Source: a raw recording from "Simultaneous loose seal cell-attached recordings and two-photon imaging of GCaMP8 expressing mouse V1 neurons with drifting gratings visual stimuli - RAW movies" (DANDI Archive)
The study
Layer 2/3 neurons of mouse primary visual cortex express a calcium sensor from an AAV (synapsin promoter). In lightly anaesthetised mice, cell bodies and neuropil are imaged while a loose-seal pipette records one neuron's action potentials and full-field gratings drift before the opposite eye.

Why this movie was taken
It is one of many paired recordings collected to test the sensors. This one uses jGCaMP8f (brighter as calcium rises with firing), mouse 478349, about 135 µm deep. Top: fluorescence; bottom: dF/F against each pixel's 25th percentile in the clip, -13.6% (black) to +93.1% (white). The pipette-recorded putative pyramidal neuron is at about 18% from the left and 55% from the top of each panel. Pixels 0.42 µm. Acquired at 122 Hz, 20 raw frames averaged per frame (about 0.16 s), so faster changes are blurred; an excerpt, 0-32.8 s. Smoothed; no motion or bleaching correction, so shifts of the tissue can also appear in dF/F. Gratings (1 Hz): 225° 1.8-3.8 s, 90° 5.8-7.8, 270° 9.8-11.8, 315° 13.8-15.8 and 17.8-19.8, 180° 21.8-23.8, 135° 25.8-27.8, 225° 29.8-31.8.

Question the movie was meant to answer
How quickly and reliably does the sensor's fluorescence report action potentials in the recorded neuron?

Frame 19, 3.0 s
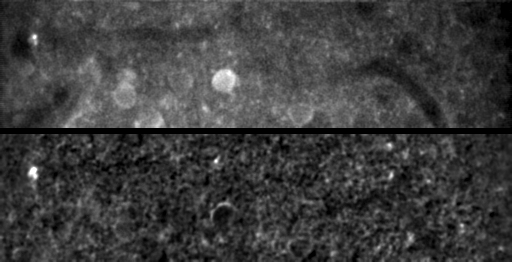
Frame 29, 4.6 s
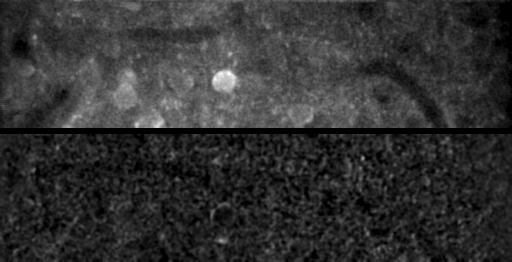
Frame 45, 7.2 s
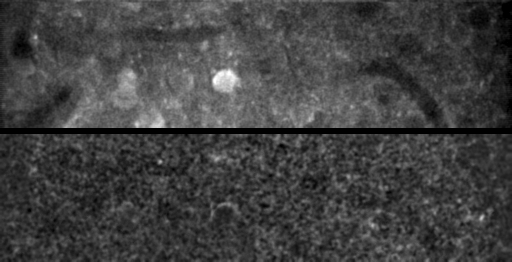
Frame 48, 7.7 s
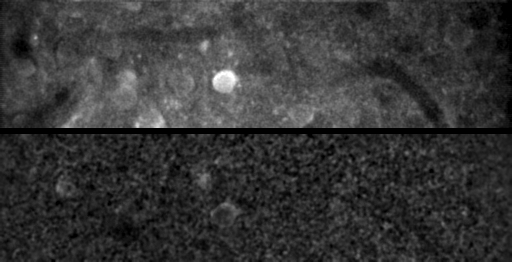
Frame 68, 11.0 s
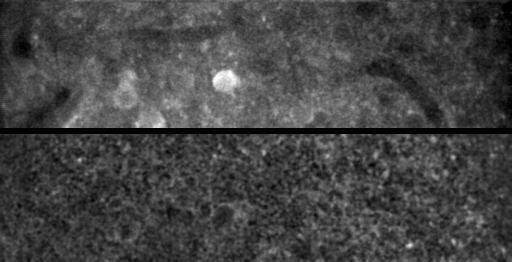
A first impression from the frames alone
The recorded neuron's large spike trains fall in the late blank and stop about when the next grating starts. Using the pipette times in the notes, all four groups of four or more spikes come before a grating onset: 1.7 s (grating 1.8), 13.1-13.4 (13.8), 20.5-21.3 (21.8) and 25.2-25.7 s (25.8). The 13.1, 20.5 and 25.2 s trains start about 1.3, 0.7 and 1.4 s after the previous grating ends. By the spikes listed, roughly 26 fall in blanks and 15 in gratings over similar total time. This could be a suppressed-by-contrast cell, delayed rebound after grating offset, timing learned from the fixed 4 s cycle, or spontaneous up-states that coincide by chance. The notes called these trains spontaneous without considering their position in the cycle. Only about half of the blanks contain one, so the evidence is thin.

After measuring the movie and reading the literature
Pre-grating spike clusters: real spikes, timing unproven
In this half-minute clip one mouse visual-cortex neuron fired its four largest listed spike groups while the screen was grey, but four groups are too few to tell a link to the stimulus cycle from chance, and no other movie of the same cell could be checked.

The test this claim needs, the same neuron over its other trials with blanks of varied length, could not be run. What follows rests on one cell, eight grating onsets and four large spike groups.

The spikes are real and belong to the recorded cell. A map of correlation with the pipette's spike list outlines one dim soma, and its calcium follows the spikes by one frame with r=0.80. Each group gives a transient of 13 to 36% against noise near 1.7%. Averaging and smoothing cannot create electrically recorded spikes.

All four groups fall in grey blanks, and 4 of 8 onsets have one in the preceding 1.3 s. Blanks hold 27 spikes, gratings 15. The claim that firing stops about when the grating starts is half right: two groups end 0.4-0.5 s earlier, and the first runs on into five spikes during the 225 degree grating. When spikes up to a second apart are joined, 4 of 5 bouts start in blanks.

Evidence for a link to the cycle is four of four groups in blanks (p=0.021) and a late-blank excess (p about 0.02), with thresholds chosen after seeing the data. Evidence against is the plain blank excess (p=0.21-0.28) and tests without a chosen window (p=0.10 and 0.31; 0.15 and 0.43). Those negative tests are weak: they would detect a full late-blank effect only 32-39% of the time. So the data neither establish nor exclude it. I put chance placement of spontaneous clusters at about 65%.

The proposed mechanisms are untested. Suppression by gratings sits badly with eleven spikes in the first second of gratings and none in the first half second of blanks. Offset rebound would have to be absent in 4 of 7 full blanks. Anticipation is unlikely in an anaesthetised mouse without stated training. Neuropil rises slightly in four of four groups (p=0.058), so shared up-states are possible, but the nearest active neighbour joins clearly in only one. Pipette current, applied in a small subset of recordings, is not excluded.

Recorded cells in five other movies show no significant late-blank firing, 0 of 5, though one leans that way (8 of 14 spikes, p=0.15) and one has only two spikes. A screen of 63 imaged spots found none but also failed to find grating preference, so it says nothing.

The source passages read do not analyse spikes by stimulus phase. The nearest paper opened describes V1 cells in awake mice that ramp before the end of a grey interval (PMC10849505). If real, this would be one more cell of that sort under anaesthesia. The short excerpt alone can produce the pattern.

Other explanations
1. Grating-suppressed (suppressed-by-contrast) cell, about 8%. For: 27 against 15 spikes. Against: 11 spikes in the first second of gratings and 0 in the first 0.5 s of blanks; gratings at 1.8 and 17.8 s each carry 5 spikes; blank excess p=0.25-0.28.
2. Delayed offset rebound, about 9%. For: three groups start about 1.3, 0.7 and 1.4 s after offset. Against: absent after 4 of 7 gratings with a full blank; latency varies twofold. The fixed 2 s blank cannot separate it from rival 3.
3. Learned timing of the 4 s cycle, about 3%. For: 4 of 8 onsets are preceded by a group. Against: anaesthetised mouse, no training stated, lead 0.1-1.3 s.
4. Cortical up-states, a possible source of chance clusters and not exclusive of them. For: neuropil rises in 4 of 4 groups (5.7, 2.0, 2.3, 1.0%; mean 2.8%, p=0.058) and a neighbour rises at 20.5 s (+11.7%). Against: that neighbour changes by 0.7, 0.4 and -9.7% at the others (mean p=0.53). Cannot be decided without field potential.
5. DC current through the pipette, about 5%. A small subset of recordings was microstimulated to raise firing; nothing in the record says whether this one was. Untested.
6. Remaining about 10%: other or mixed causes.
Processing: averaging 20 frames, smoothing, the dF/F baseline and lack of motion correction cannot create the electrically recorded spikes. The spike list is rounded to 0.1 s, so the 1.7 s group and the 1.8 s onset cannot be ordered better than that; the onset mark could not be checked in the image (dark pixels 49.7 against 48.7, SD 1.9). Excerpting can produce the result: 4,020 of 19,520 raw frames, eight onsets.

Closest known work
PMC10849505, opened in passages, nearest: in awake-mouse V1 L2/3 a subpopulation ramps up to the end of an 800 ms grey period, present at baseline and not changed significantly by training. Same: firing before onset in a fixed grey interval, V1 L2/3. Different: awake, population imaging, blocks of 100 sequences, shorter grey. Left as new if the effect were real: only a single electrically recorded cell under anaesthesia with a 2 s blank.
PMC4537103, opened in passages: late depolarisation peaking about 0.4-2.0 s after onset of a brief flash in awake mouse V1. Same: slow late activity. Different: locked to a flash, whole-cell, in all neurons tested.
PMC12369306, search summary only: rebound spiking after optogenetic stimulation of interneurons in anaesthetised mouse V1; different trigger.
PMC10060165, source, opened in passages: same data type, no analysis by stimulus phase found.
Suppressed-by-contrast V1 cells are established knowledge; the searches returned no dedicated paper.

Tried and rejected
Circular shift, gap shuffle, trial sign-flip, vector strength and window scan, with a power simulation showing that the window-free tests miss most effects of this size. Neighbour and neuropil up-state test: undecided. Screen of 63 spots: uninformative, positive control failed. Monitor light leak as an onset mark: inconclusive. Motion and repeated frames: excluded as a cause. An earlier draft of this report said that two blanks held one spike, that most onsets lacked a group and that chance was 75% likely; a check corrected these. Novelty 'not real' here means not shown beyond chance, not shown to be absent.

